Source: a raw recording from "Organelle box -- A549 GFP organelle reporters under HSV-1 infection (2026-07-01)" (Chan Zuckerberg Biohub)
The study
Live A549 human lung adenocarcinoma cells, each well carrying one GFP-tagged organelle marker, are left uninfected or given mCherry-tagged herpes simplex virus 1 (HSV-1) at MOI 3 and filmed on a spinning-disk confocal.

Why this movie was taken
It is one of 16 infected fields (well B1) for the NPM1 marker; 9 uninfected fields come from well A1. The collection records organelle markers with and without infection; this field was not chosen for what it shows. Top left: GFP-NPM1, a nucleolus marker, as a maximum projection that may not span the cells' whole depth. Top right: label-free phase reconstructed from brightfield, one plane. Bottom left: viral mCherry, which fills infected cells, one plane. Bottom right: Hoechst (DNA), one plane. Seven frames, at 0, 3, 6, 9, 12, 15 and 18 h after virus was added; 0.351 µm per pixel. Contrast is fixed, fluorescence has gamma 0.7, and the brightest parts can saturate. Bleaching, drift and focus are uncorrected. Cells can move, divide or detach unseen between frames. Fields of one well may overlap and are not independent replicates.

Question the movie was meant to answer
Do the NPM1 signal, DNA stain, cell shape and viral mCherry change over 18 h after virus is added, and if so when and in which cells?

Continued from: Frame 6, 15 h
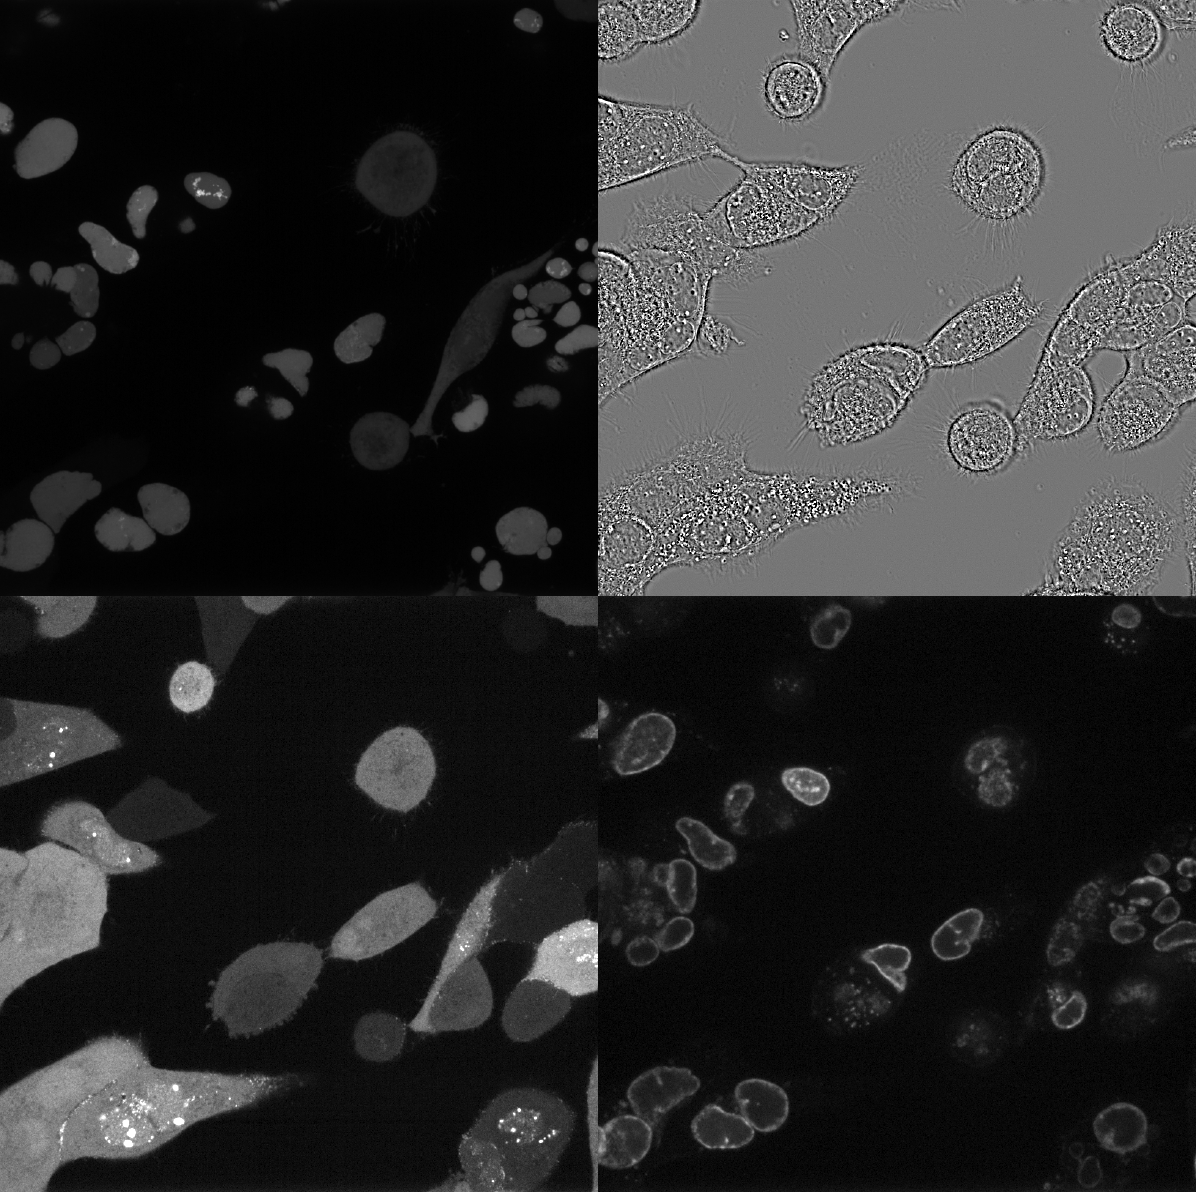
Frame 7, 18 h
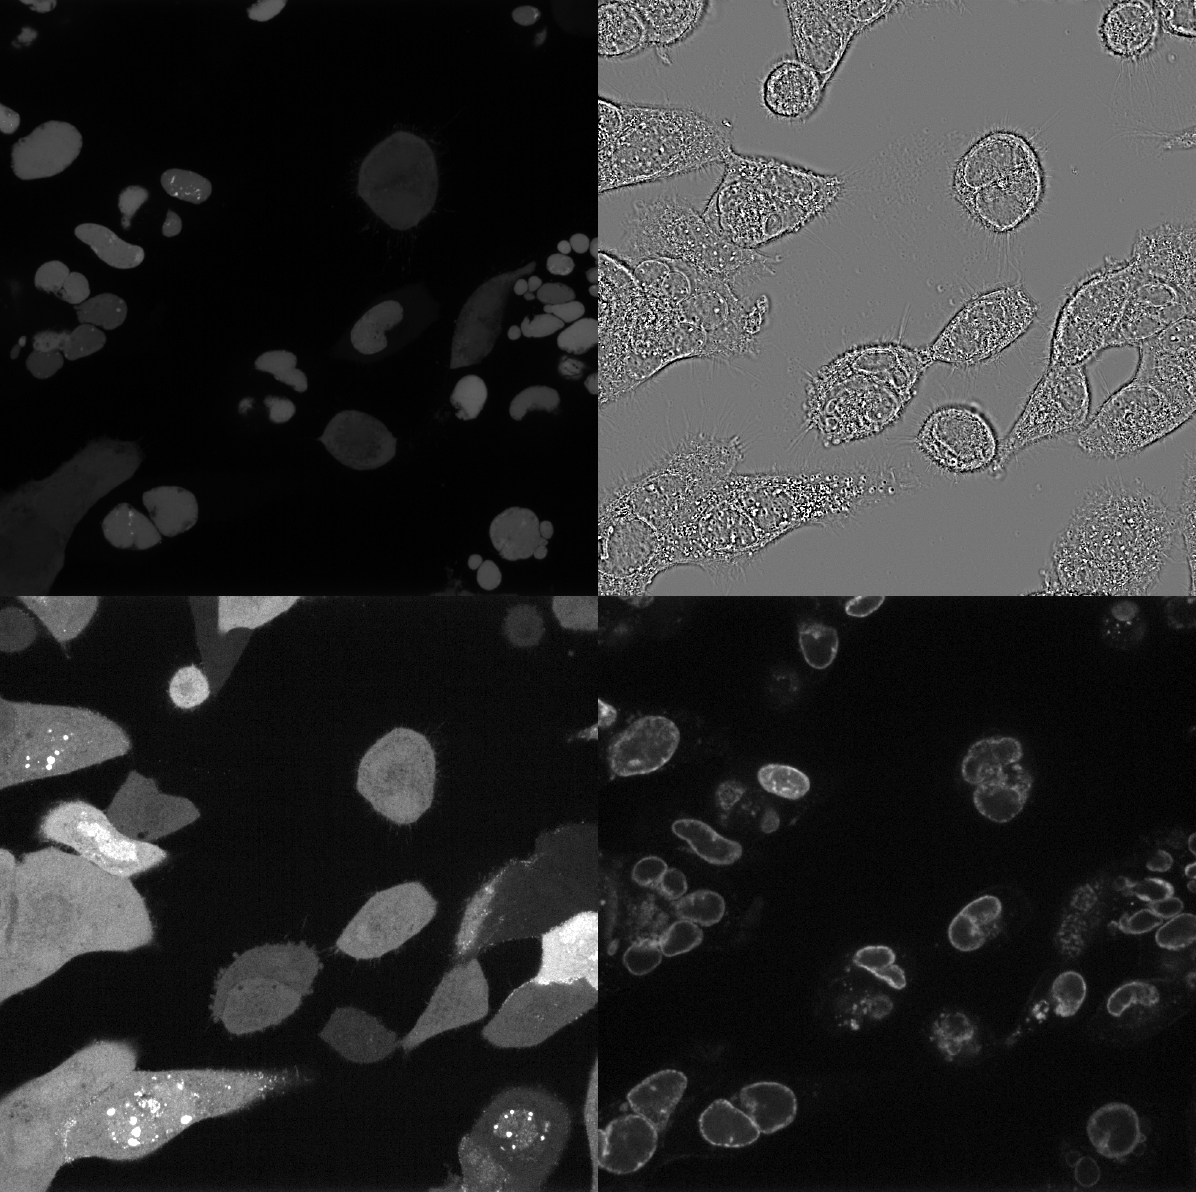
Infection has probably reached the last strongly nucleolar cell in the flat group: its nucleolar NPM1 has fallen by about half to dim granules, with no mCherry detectable over the nucleus, so dispersal can precede clear reporter signal. A nearby mCherry-positive cell of the group has brightened sharply, most of all over its nucleus, perhaps through nuclear accumulation of viral protein.

Nuclear leakage is spreading. Two lower-left nuclei have lost NPM1 to a shared cytoplasm while their Hoechst rims remain, whereas the adjacent pair retains it. Losing both together fits a syncytium. The central nucleus still holds most of its NPM1, with a faint cytoplasmic haze that suggests early leakage. In the upper rounded cell, lobed Hoechst rims are visible again, so the patchiness at 15 h was partly focus; leakage probably reflects permeable envelopes rather than wholesale nuclear disintegration.

In the adjoining central cell, the round inner body is now slightly brighter in mCherry than its surroundings and still sharply bounded, so it has kept a separate cytoplasm while its own expression caught up. The leaky lower rounded cell has become angular, so it can still change shape.

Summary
Nucleoli assemble ribosomes, and NPM1 stays concentrated in them while their granular component is intact. HSV-1 expresses and copies its genome in the same nucleus. At 0 h most nuclei held compact NPM1-rich nucleoli and no cell was mCherry-filled. By 3 h many nucleoli were dim and granular and a few cells had rounded, still without detectable reporter. At 6 h weak mCherry appeared, with the first Hoechst rims, while many cells contracted. By 9 h reporter had risen sharply and NPM1 in positive cells was mostly nucleoplasmic. From 12 h Hoechst rims became common and some nuclei looked swollen, probably because replication compartments pressed chromatin outward. Two rounded cells, one bright and one nearly dark, shared their mCherry evenly by 12 h, strongly suggesting fusion. At 15 h some cells had GFP-NPM1 throughout the cytoplasm, and more did by 18 h, including a lower-left cell with two intact Hoechst rims, suggesting permeable nuclear envelopes. Infection was staggered: the flat upper group kept bright nucleoli longest, and its last strongly nucleolar nucleus faded by 18 h. Some rounded cells re-spread, one of them with many small nuclei after a probable mitosis at 9 h.

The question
Answered for timing, less so for cause. All four readouts change. The typical nucleolus-to-nucleoplasm NPM1 ratio falls from about 5.2 at 0 h to 3.9 at 3 h, 2.1 at 9 h and 1.4 at 18 h. mCherry is detectable at 6 h and climbs through 18 h; shape changes begin by 3 h and become widespread by 6 h. Hoechst rims start in a few cells at 6 h and dominate by 15 h. Three uninfected fields keep compact nucleoli (ratio about 4.2 to 5.5) and spread cells to 18 h, with no mCherry, and another infected field repeats the decline. Dye and light alone therefore do not explain these changes, and control nucleoplasmic GFP dims by under a fifth. The 3 h changes go with virus exposure, but the absent reporter prevents assigning them to infection of particular cells. The flat group at 6 and 9 h gives the best internal comparison: mCherry-negative cells kept nucleoli while positive ones lost them. One infected and one uninfected well were compared, and focus and cell movement limit tracking.

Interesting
1. NPM1 dispersal can precede clear reporter, both at 3 h and at 18 h, when one nucleus in the flat group had only dim granules without detectable mCherry. Early viral proteins acting on host transcriptional kinases are one possibility, since CDK9 inhibitors disperse nucleoli (PMC10723795); viral UL24 can redistribute NPM1 by itself (PMC3019417), perhaps later. Moderate confidence. Stain for ICP4 and nascent rRNA, and compare UV-inactivated virus.

2. Nuclear leakage does not follow reporter brightness. A dim rounded cell had leaked by 15 h, while a brighter lower-left nuclear pair retained NPM1 at 18 h. Envelope failure may depend on infection stage or cell death. The difference is clear, its cause uncertain. Test with a nuclear-import reporter, lamin imaging and caspase inhibitors.

3. mCherry puncta lie inside Hoechst rims in three cells: lower right from 9 h, lower left from 12 h and upper left from 15 h. That favours intranuclear viral assemblies over lysosomes, although vesicles above or below nuclei remain possible and other puncta lie outside nuclei. Moderate confidence. Test with z-stacks, lysosome and capsid staining, and by identifying the tagged protein.

